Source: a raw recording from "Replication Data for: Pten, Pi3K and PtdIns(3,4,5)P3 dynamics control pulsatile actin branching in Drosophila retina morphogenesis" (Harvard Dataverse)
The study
The authors film living Drosophila retinas, probably pupal, and compare wild-type eyes with eyes altered in Pten, Pi3K or Rac, using reporters of junctions, F-actin, myosin II and signalling molecules. As general background, each ommatidium has four cone cells inside two primary pigment cells, surrounded by lattice cells and bristles.

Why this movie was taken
It is one of six one-minute laser-ablation recordings, three from one wild-type eye and three from one pten3 mutant eye, made so that the response to cutting a cell contact can be compared. This is the first of the three cuts in the wild-type eye. Grey is alpha-Catenin::Venus, marking adherens junctions, seen face-on. There are 120 frames, 0.5 s apart according to an archive note (0 to 59.5 s), at 0.050 µm per pixel. The time and place of the cut, and any pause for it, are not recorded; it is inferred to fall within the first few seconds. The exact age is unknown. The movie is a single confocal plane, cropped, lightly smoothed and enlarged twofold with fixed contrast, so focus changes can alter what is visible, and frame-to-frame graininess is photon noise.

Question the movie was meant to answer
How, if at all, do the junctions near a laser-cut contact change over the following minute in a wild-type eye?

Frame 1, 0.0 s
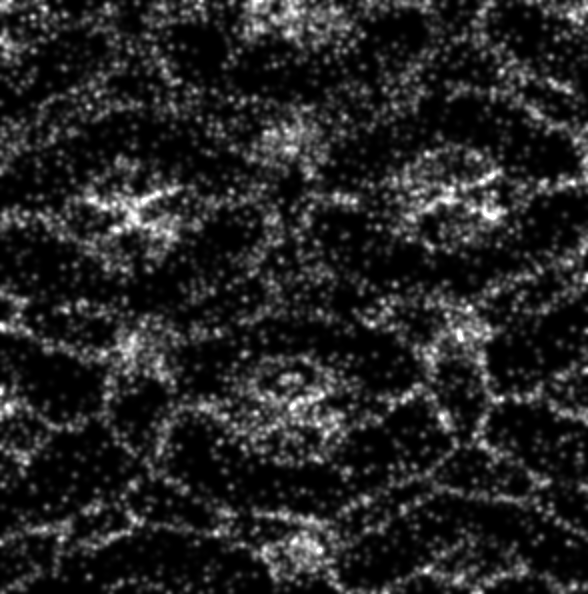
This is a sheet of Drosophila retinal epithelium viewed at its apical surface, where adherens junctions hold each cell to its neighbours. Alpha-Catenin links the cadherin–β-catenin complex to F-actin, so alpha-Catenin::Venus marks where adhesion meets the contractile cytoskeleton. In other epithelia, myosin II pulling on this actin puts contacts under tension, while adhesion tends to lengthen them and neighbouring cells resist deformation. Contact lengths, and so the lattice's geometry, reflect that balance. Cutting a contact probes it: the speed at which its end vertices spring apart reports tension relative to viscous drag, and the following seconds can show whether the cells pull the contact back together or rebuild it.

The tissue is already patterned. Three ommatidia show compact cone-cell clusters with strong junctional signal, each enclosed by broad primary pigment cells whose junction-free apices look dark. The two primary cells meet in short contacts flanking the cone cells, clearest beside the lower ommatidium. Narrow lattice cells separate the units, and the dense patches between ommatidia are probably bristle groups. The lower lattice is sharply outlined but the upper is diffuse, probably because the curved eye leaves the single focal plane there. No gap or recoil identifies a cut yet, so I take this as the resting arrangement, though one frame cannot show tension.

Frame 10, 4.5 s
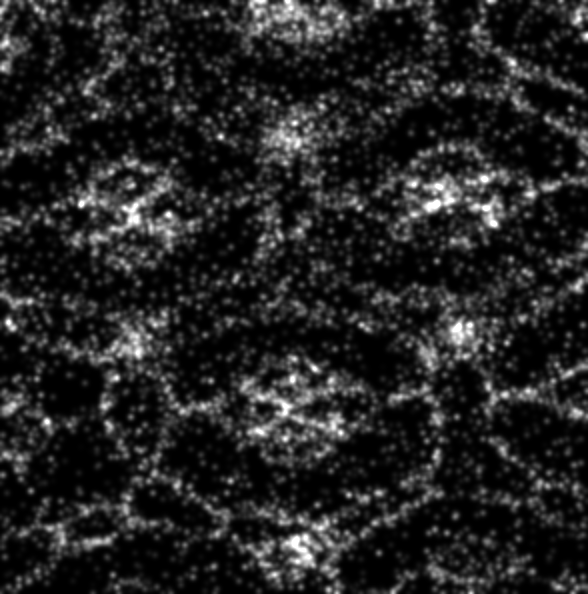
The best candidate for the cut is the short contact between two lattice cells at the lower end of the narrow lattice cell beside the lower ommatidium. This narrow cell hangs from a bristle group, and the cell below it is triangular and sits at the next corner of the hexagon, so they are probably a secondary and a tertiary pigment cell, the latter normally occupying hexagon vertices [PMC2737617]. Through about 2 s the narrow cell's two long sides converge on that contact, which is about 1.1 to 1.2 µm long. By 4 to 4.5 s the contact is gone, the sides have splayed apart, and the spacing at its level has roughly doubled to 2.5 µm.

This looks like recoil: the contact probably carried actomyosin tension, and once it was severed the surrounding junctions pulled its vertices outward, at first about 0.3 to 0.4 µm/s in total. The vertex toward the neighbouring ommatidium moves farther than the one toward the lower ommatidium. In pupal retina, recoil speed after cutting a contact is used as a proxy for tension and tracks myosin II levels [PMC5443664], but myosin is not seen here. The matching lattice cell on the ommatidium's other side keeps its shape, so the response seems local.

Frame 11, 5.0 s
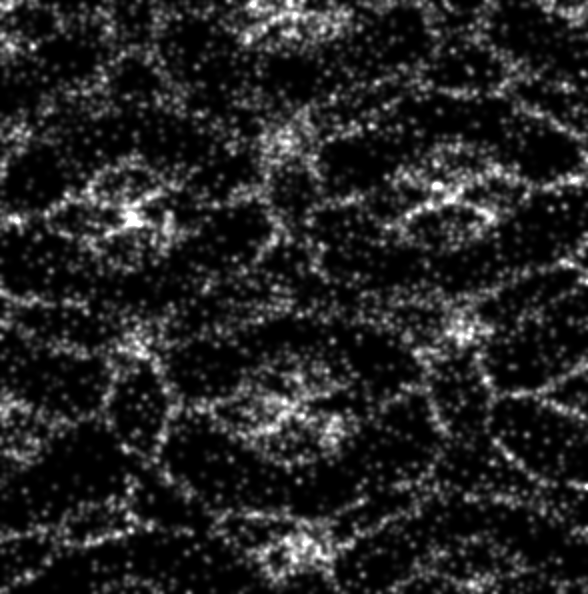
The cut lattice cell beside the lower ommatidium stays open over this half second. Its two long sides diverge toward the lower end and no border joins them where the contact was, so its apex runs on without a visible boundary into that of the triangular lattice cell below. Any widening in so short a step is within the scatter, so it cannot show whether recoil has stopped or is still under way as stored tension is released against cytoplasmic and junctional drag. I see no sign of re-closure. The uncut lattice cell on the ommatidium's other side still tapers to its lower end, which again suggests a local response.

Elsewhere, junctions sharpen or blur in the same instant: the lattice cell between the two upper ommatidia becomes outlined and a smooth cone-cell arc appears at upper right, while the lower cone cells blur. Changes this fast are mostly photon noise in single frames rather than junction assembly or alpha-Catenin recruitment, so intensity is a poor guide here, whereas the displaced borders are a real movement.

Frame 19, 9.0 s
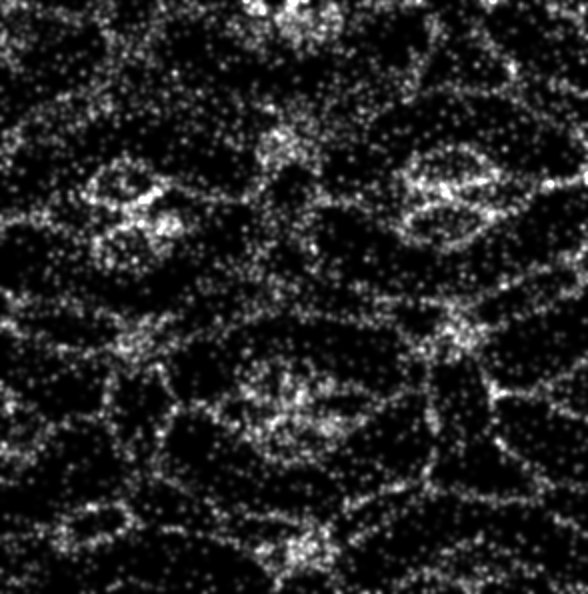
The cut junction is still opening, now more slowly: the former ends of the severed contact move from about 2.5 µm apart at 5 s to 3.0 µm at 9 s, roughly 0.12 µm/s and about a third of the first recoil speed. Both sides retreat at similar rates. Such slowing is expected when junctions relax against viscous drag as their stored tension is spent, though continuing pull from the neighbours would look similar. Nothing yet shows the cells drawing the ends back together.

The opened lattice cell has joined the triangular lattice cell below into one apparent space. Its far edge, running between the widely spaced lower corners, is the triangular cell's own intact border with the ommatidium below; it was there before the cut and is not a rebuilt contact. The severed ends are the two kinks higher up, where each side changes direction.

The upper-right cone cells look crisply outlined at 9 s, but cone-cell outlines come and go between single frames throughout, so noise is likelier than junction remodelling.

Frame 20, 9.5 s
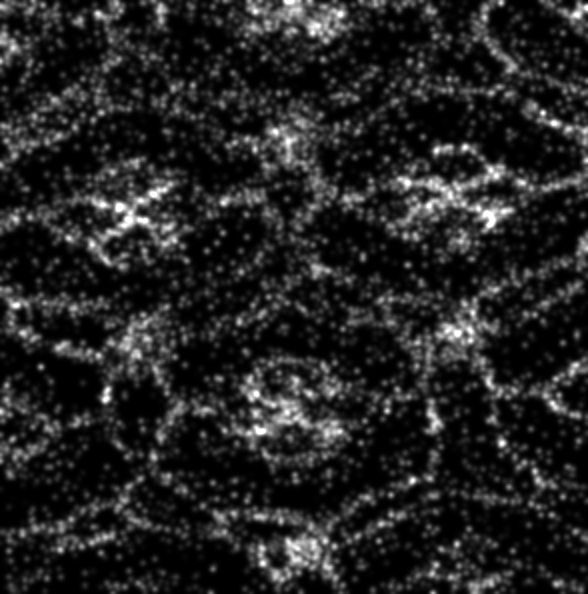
The cut site looks the same across this half second, as it should if the gap is opening by only about 0.1 µm/s: such a step is too small to see between two frames. The former ends of the severed contact remain splayed by about 3 µm, and the triangular lattice cell's border with the ommatidium below still spans the far side of the joined space, fainter but in place. There is no sign that the cells are pulling the ends together, and a single short interval cannot show that they have reached force balance. The uncut lattice cell on the ommatidium's other side still narrows to its lower end, so the response remains local.

The larger differences are in cone cells far from the cut. In the upper-right cluster the lower cone cell loses its closed outline, while the central contacts of the upper-left cluster and the outer rim of the lower one become clearer. Junction disassembly and assembly in several ommatidia within 0.5 s is implausible; photon noise in single frames explains most of it, so this is not evidence of remodelling.

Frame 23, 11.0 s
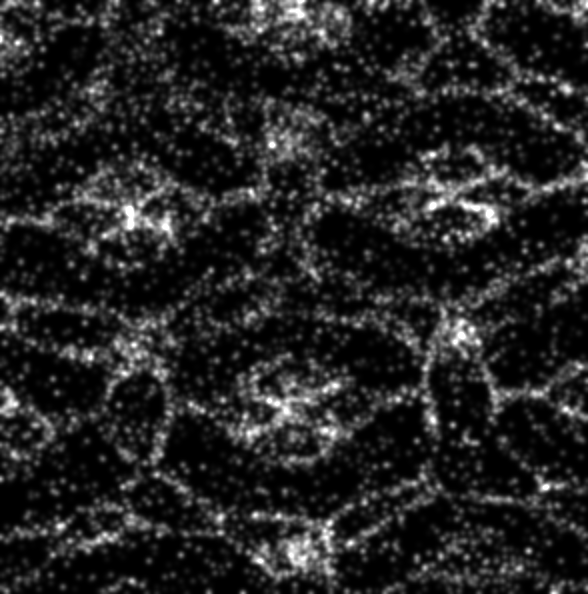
The cut site goes on opening: the severed contact's former ends move from about 3.0 to 3.3 µm apart by 11 s, as both sides of the lattice cell retreat at similar speeds. The relaxation is therefore still in progress, slower than at first, and there is no sign that the cells are contracting the gap or rebuilding the contact.

By 11 s the opened lattice cell's outline shows where it deforms. Its sides stay close together beside the bristle group and diverge toward the lost contact. The side facing the neighbouring ommatidium bends outward below the point where that ommatidium's two primary cells meet it. Intact junctions at the bristle group probably anchor the cell's upper end. The primary-cell vertex is a softer hold: it has itself been drawn outward by a few tenths of a micrometre since the start, so the pull, or the release, reaches the neighbouring primary cells. The uncut lattice cell opposite keeps its closed, tapered outline.

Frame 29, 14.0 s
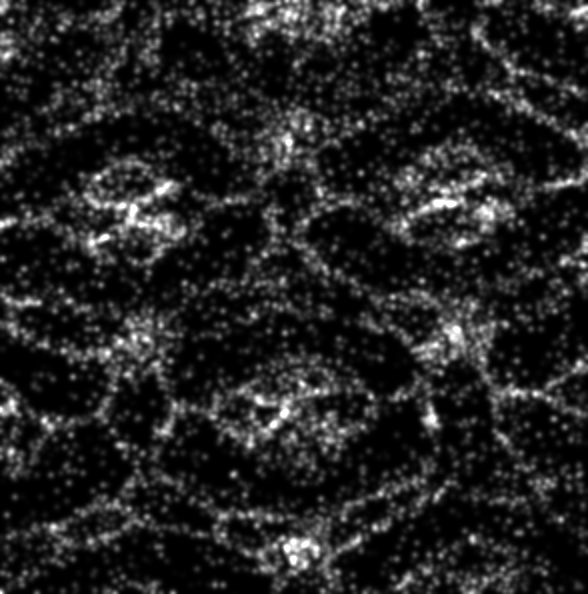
The cut site widens a little further over these 3 s, from about 3.3 to 3.5 µm between the former ends of the severed contact. About 12 s after the cut the surrounding junctions have not begun to close the gap; they are still yielding, ever more slowly. This fits viscoelastic relaxation, in which resistance from junctions and cytoplasm stretches the recoil over many seconds, although a continuing pull by neighbouring cells could add to it. The opposite lattice cell keeps its tapered shape.

A strong alpha-Catenin segment lies on the opened cell's side, just below where the lower ommatidium's primary-cell border meets it. It was equally strong before the cut and varies between single frames without a trend, so it does not show adhesion complexes being recruited in response. The segment swings outward with the side, so it marks the same junction being displaced.

Far from the cut, a lattice-cell border below the upper-right ommatidium and an upper-left cone-cell outline become continuous while other contacts blur, again more like single-frame noise than junction assembly.

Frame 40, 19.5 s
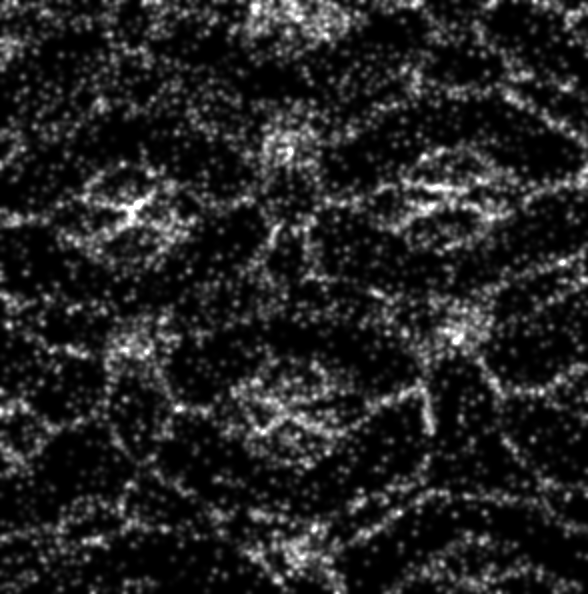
The cut site continues its slow opening over these 5.5 s: the former ends of the severed contact drift from about 3.5 to 3.9 µm apart, both sides moving outward at about 0.04 µm/s each. Wild-type cells have thus not pulled the ends together, and about 18 s after the cut any contractile repair is absent or weaker than the outward relaxation. The far border of the triangular lattice cell again runs clearly between the lower corners, so its fading at 14 s was loss of signal, not of the junction. No new border joins the severed ends, and the opposite lattice cell still tapers to a closed lower end.

A faint alpha-Catenin streak has lingered since about 10 s in the middle of the gap, along the cell's long axis and across the line of the lost contact. It may be a remnant of the cut junction or displaced membrane; it touches neither former end, so it is not a rebuilt contact.

Where the lower ommatidium's primary-cell border meets the opened cell, both that border and the adjoining side are continuous. The side has stayed strongly labelled since before the cut, which shows persistent adhesion rather than progressive reinforcement.

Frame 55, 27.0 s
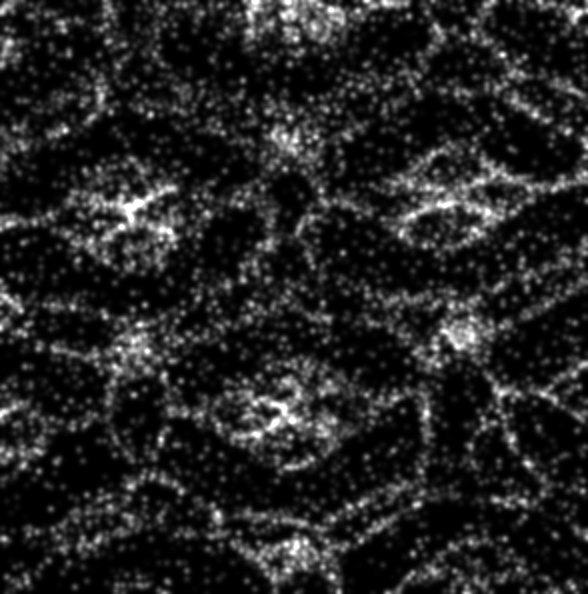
The cut site keeps relaxing outward over these 7.5 s, from about 3.9 to 4.3 µm between the former ends of the severed contact, at about half the speed of the preceding 10 s. Roughly 25 s after the cut the surrounding junctions are approaching a new balance without having reached it, and any active repair is too slow or weak to oppose the opening.

Below the lower ommatidium, a neighbouring lattice cell shows two clear parallel edges that converge on the nearer lower corner of the joined space. That corner is therefore an intact meeting point of lattice cells, and the far border belongs to the triangular cell where it faces the ommatidium below, not to a rebuilt contact.

At 27 s the faint streak in the middle of the gap briefly sharpens into a curved line that reaches up toward the side facing the neighbouring ommatidium. Restored adhesion would label this way, but the line is broken again by 28 s and does not link the two severed ends, so the dim underlying streak is more likely residual junction or membrane material. Cone-cell outlines flicker without a trend, and the opposite lattice cell stays closed, so the lasting deformation remains local.

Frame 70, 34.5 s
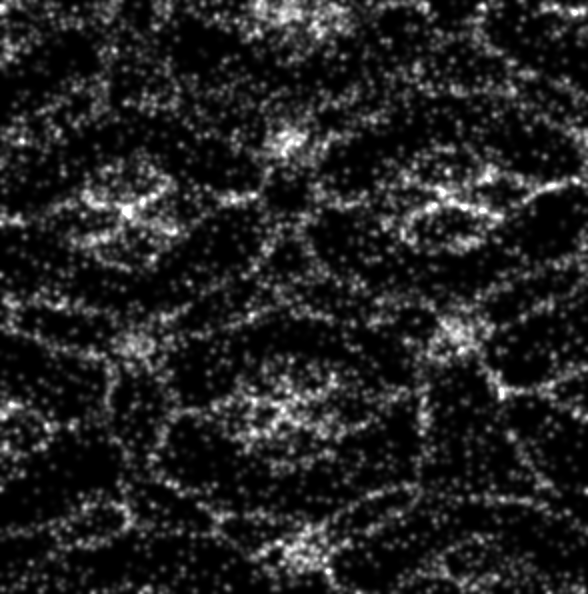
The cut site opens only slightly now, to about 4.4 µm between the former ends of the severed contact some 32 s after the cut, while the triangular lattice cell's far border again arches between the lower corners. Most of the releasable tension has probably been spent, and the wild-type cells have not pulled the vertices together, so any contractile response remains weaker than this residual outward drift.

The curved line that reached across part of the opened space at 27 s has not persisted: by 34.5 s no continuous border joins the severed ends, although a dim streak of alpha-Catenin remains in the middle of the gap. A new adhesive contact would be expected to last, strengthen and connect the vertices, so this weakens the idea of rebuilding and favours residual material made briefly clearer by noise.

The lattice-cell side facing the lower ommatidium's primary cells keeps its alpha-Catenin, with patchy brightness but no steady gain, suggesting that adhesion there survives without visible reinforcement. The opposite lattice cell still narrows downward, although its lower end is indistinct at 34.5 s. Lattice borders and cone-cell outlines elsewhere come and go without a trend.

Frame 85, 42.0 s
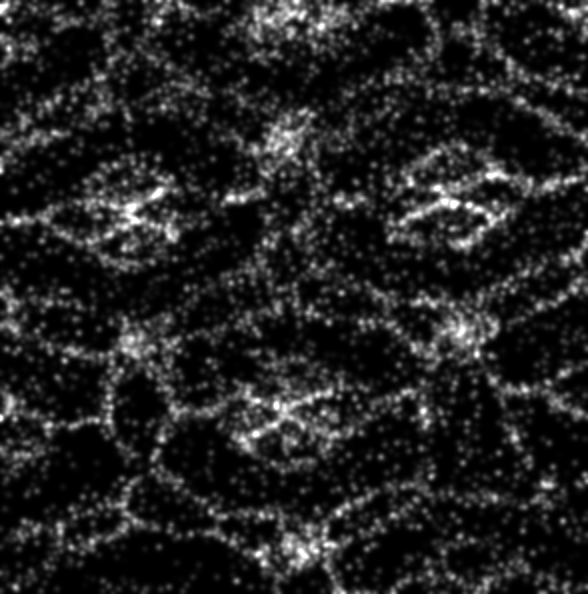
The cut site is still creeping open about 40 s after the cut: the former ends of the severed contact move from about 4.4 to 4.65 µm apart over these 7.5 s, roughly 0.03 µm/s and about a tenth of the first recoil speed. The wild-type cells therefore show no contraction, only the tail of a slow outward relaxation. The opened lattice cell still widens away from its bristle group, and the triangular cell's far border still spans the lower corners. No border joins the severed ends, so the contact has not visibly been rebuilt.

The uncut lattice cell opposite gives a useful comparison. Its sides keep the same spacing from the start and by 42 s converge on a narrow lower end next to the lattice cell below, so the indistinct end at 34.5 s was probably lost signal rather than opening. Its steady shape shows that the creep at the cut is not tissue drift.

The opened cell's side facing the lower ommatidium stays well labelled through 41 s, then becomes patchy by 42 s. So abrupt a drop is more likely noise in a single frame than adhesion loss.

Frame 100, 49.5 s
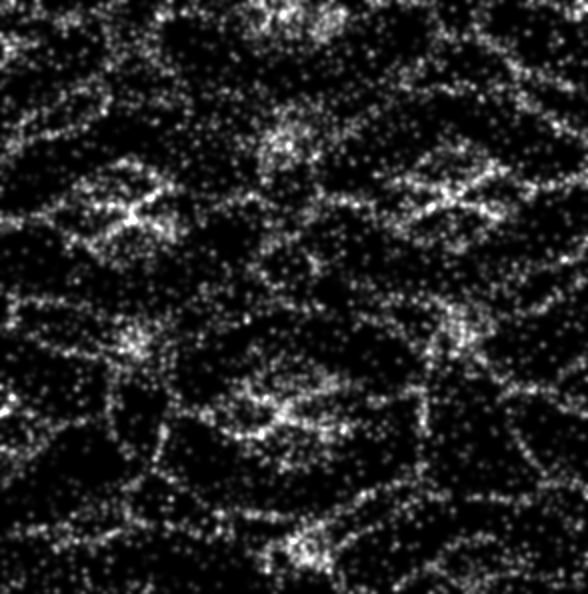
The cut site has almost stopped moving about 48 s after the cut: the former ends of the severed contact go from about 4.65 to 4.8 µm apart. By 48 s the outline of the joined space is nearly complete. Both sides run from the bristle group to the lower corners, now almost without the kinks that marked the severed ends, and the triangular cell's far border links the corners. Each side has thus straightened as though it were a single junction under tension between the points that still hold it. The wild-type cells have neither contracted this space nor rebuilt a border across it, although a slower repair could begin after this minute.

The side facing the lower ommatidium is strongly labelled again at 49.5 s, which suggests that its patchiness at 42 s was not adhesion loss.

Intact cells show the contrast. The opposite lattice cell still tapers to its lower end, and around 48 s the lattice cell between the upper ommatidia shows a narrow waist where it meets the cell below. That waist is a steady feature which single frames only sometimes resolve, not a constriction, and it suggests that lattice cells with intact end contacts stay narrow there.

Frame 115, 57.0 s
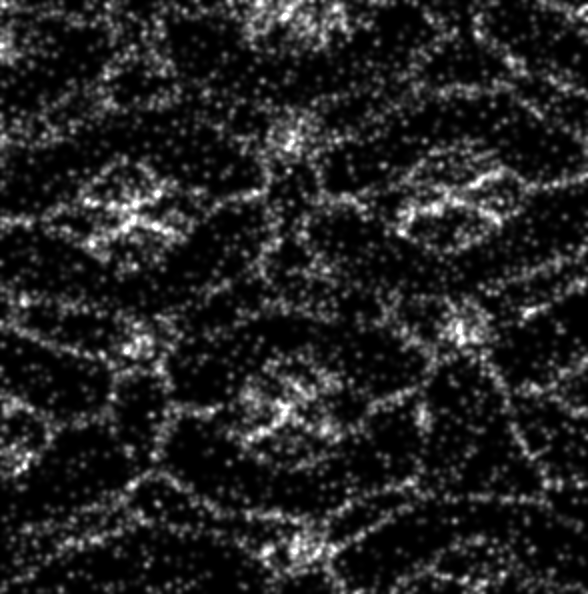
The cut site ends close to the minute in what is nearly a new balance, with no visible repair. The former ends of the severed contact are about 4.85 µm apart, barely more than at 49.5 s, and what little creep remains in the last 20 s is mainly on the side facing the neighbouring ommatidium. At 57 s the opened lattice cell still fans out from its bristle group and the triangular cell's far border still links the lower corners. The side facing the lower ommatidium is strong through 56 s, then patchy below the primary-cell border; similar dips have recovered, so this is probably noise. The opposite lattice cell still tapers.

In this wild-type eye, then, the apparent cut produced a local recoil that was fastest in the first 2 to 3 s and then slowed over tens of seconds, taking the gap to about four times the contact's length without contraction or a new border. The contact probably bore tension that its neighbours did not restore. Slower repair remains possible: this reporter does not show myosin or F-actin, and one cut cannot establish the typical response.

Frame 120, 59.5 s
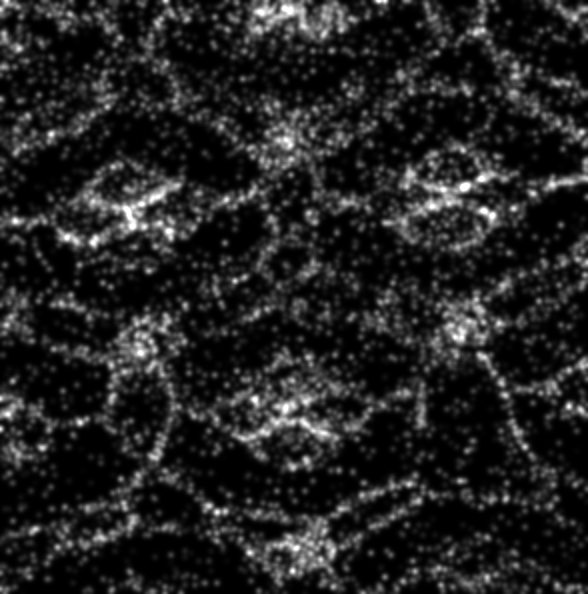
The cut site finishes the recording open, about 58 s after the cut, with the former ends of the severed contact about 4.9 µm apart and no resolvable change over these last 2.5 s. The opened lattice cell fans out from its bristle group, both of its sides now run nearly straight, and the triangular cell's far border, though patchy, still links the lower corners. No border joins the severed ends, so the wild-type cells have not visibly restored the lost contact.

The side facing the lower ommatidium is continuous down to its corner at 57.5 s and again at 59 s, then faint in its lower half at 59.5 s. Adhesion complexes are unlikely to come apart and re-form that quickly, which supports reading the 57 s patchiness as noise.

The opposite lattice cell, with its end contact intact, is well outlined and tapers to the same narrow lower end as at 0 s. That contrast suggests that this short contact normally helps hold a lattice cell's end narrow. Losing it displaces the adjoining primary-cell vertices by roughly half a micrometre and the nearest cone-cell tips by about 0.3 to 0.5 µm, while cells farther away hardly move.

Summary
The pupal retina's lattice is held in shape by adherens junctions, where alpha-Catenin couples cadherin adhesion to contractile actin. At 0 s, a lattice cell beside the lower ommatidium tapers to a contact about 1.1 to 1.2 µm long with a triangular lattice cell, probably a secondary–tertiary pigment cell contact. The contact is last seen at about 2 s. By 4.5 s it is gone and its ends have sprung to about 2.5 µm apart, probably releasing actomyosin tension.

The recoil does not stop there. It slows continuously: the ends are about 3.0 µm apart at 9 s, 3.9 µm at 19.5 s, 4.4 µm at 34.5 s and 4.9 µm at 59.5 s, four times the original length. Half of the opening is reached by about 9.5 s and 90% by about 37 s. Both sides of the opened cell lose their kinks and end nearly straight. The triangular cell's outer border was there from the start and stays. No border re-forms between the severed ends. The bristle group and the opposite lattice cell hardly move, so deformation stays local.

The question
The junctions near the cut move apart and stay apart. The first 2 to 3 s are fastest, at roughly 0.3 to 0.4 µm/s in total, falling to about a tenth of that by 34 to 48 s and close to rest at the end. They never move back, no contact is rebuilt, and alpha-Catenin on the neighbouring junctions shows no steady gain; the brightest segment was equally bright before the cut. Adjoining primary-cell vertices are drawn outward by roughly half a micrometre and the nearest cone-cell tips by about 0.3 to 0.5 µm. The other two recordings of this eye agree: the first gap is still open, at more than 5 µm, when each begins, and the second cut, on the opposite lattice cell, opens in the same way. The unrecorded cut time limits any initial recoil speed. One eye in one focal plane cannot establish the wild-type response or the effect of losing Pten.

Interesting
First, the opening is slower at late times than a single relaxation would predict from its fast start; it looks like a fast phase of a few seconds and a slow one of about 20 s. This could reflect viscous junctions with more than one relaxation process, or continuing pull by intact neighbours. Confidence is high that it keeps opening and low for the cause. Repeating cuts with myosin inhibited, at faster frame rates, could separate them.

Second, opening is slightly lopsided: the end toward the neighbouring ommatidium moves first and farther, about 2.0 µm against 1.65 µm, and is the one still creeping in the last 20 s. The two ommatidia may differ in stiffness or pull, or the cut may have been off-centre. Confidence is moderate for the asymmetry and low for its cause. Repeated cuts with recorded positions would test this.

Third, with no border between them the two lattice apices look like one space, yet a faint alpha-Catenin streak persists mid-gap from about 10 s to the end, lying across the line of the lost contact. A similar streak follows the second cut. It could be residual junction, folded membrane or laser-damaged material; it does not link the severed ends. Confidence is high that it is there and low for what it is. A membrane marker and a cytoplasmic dye in one cell would show whether the membranes were breached or only lost their junctional label.

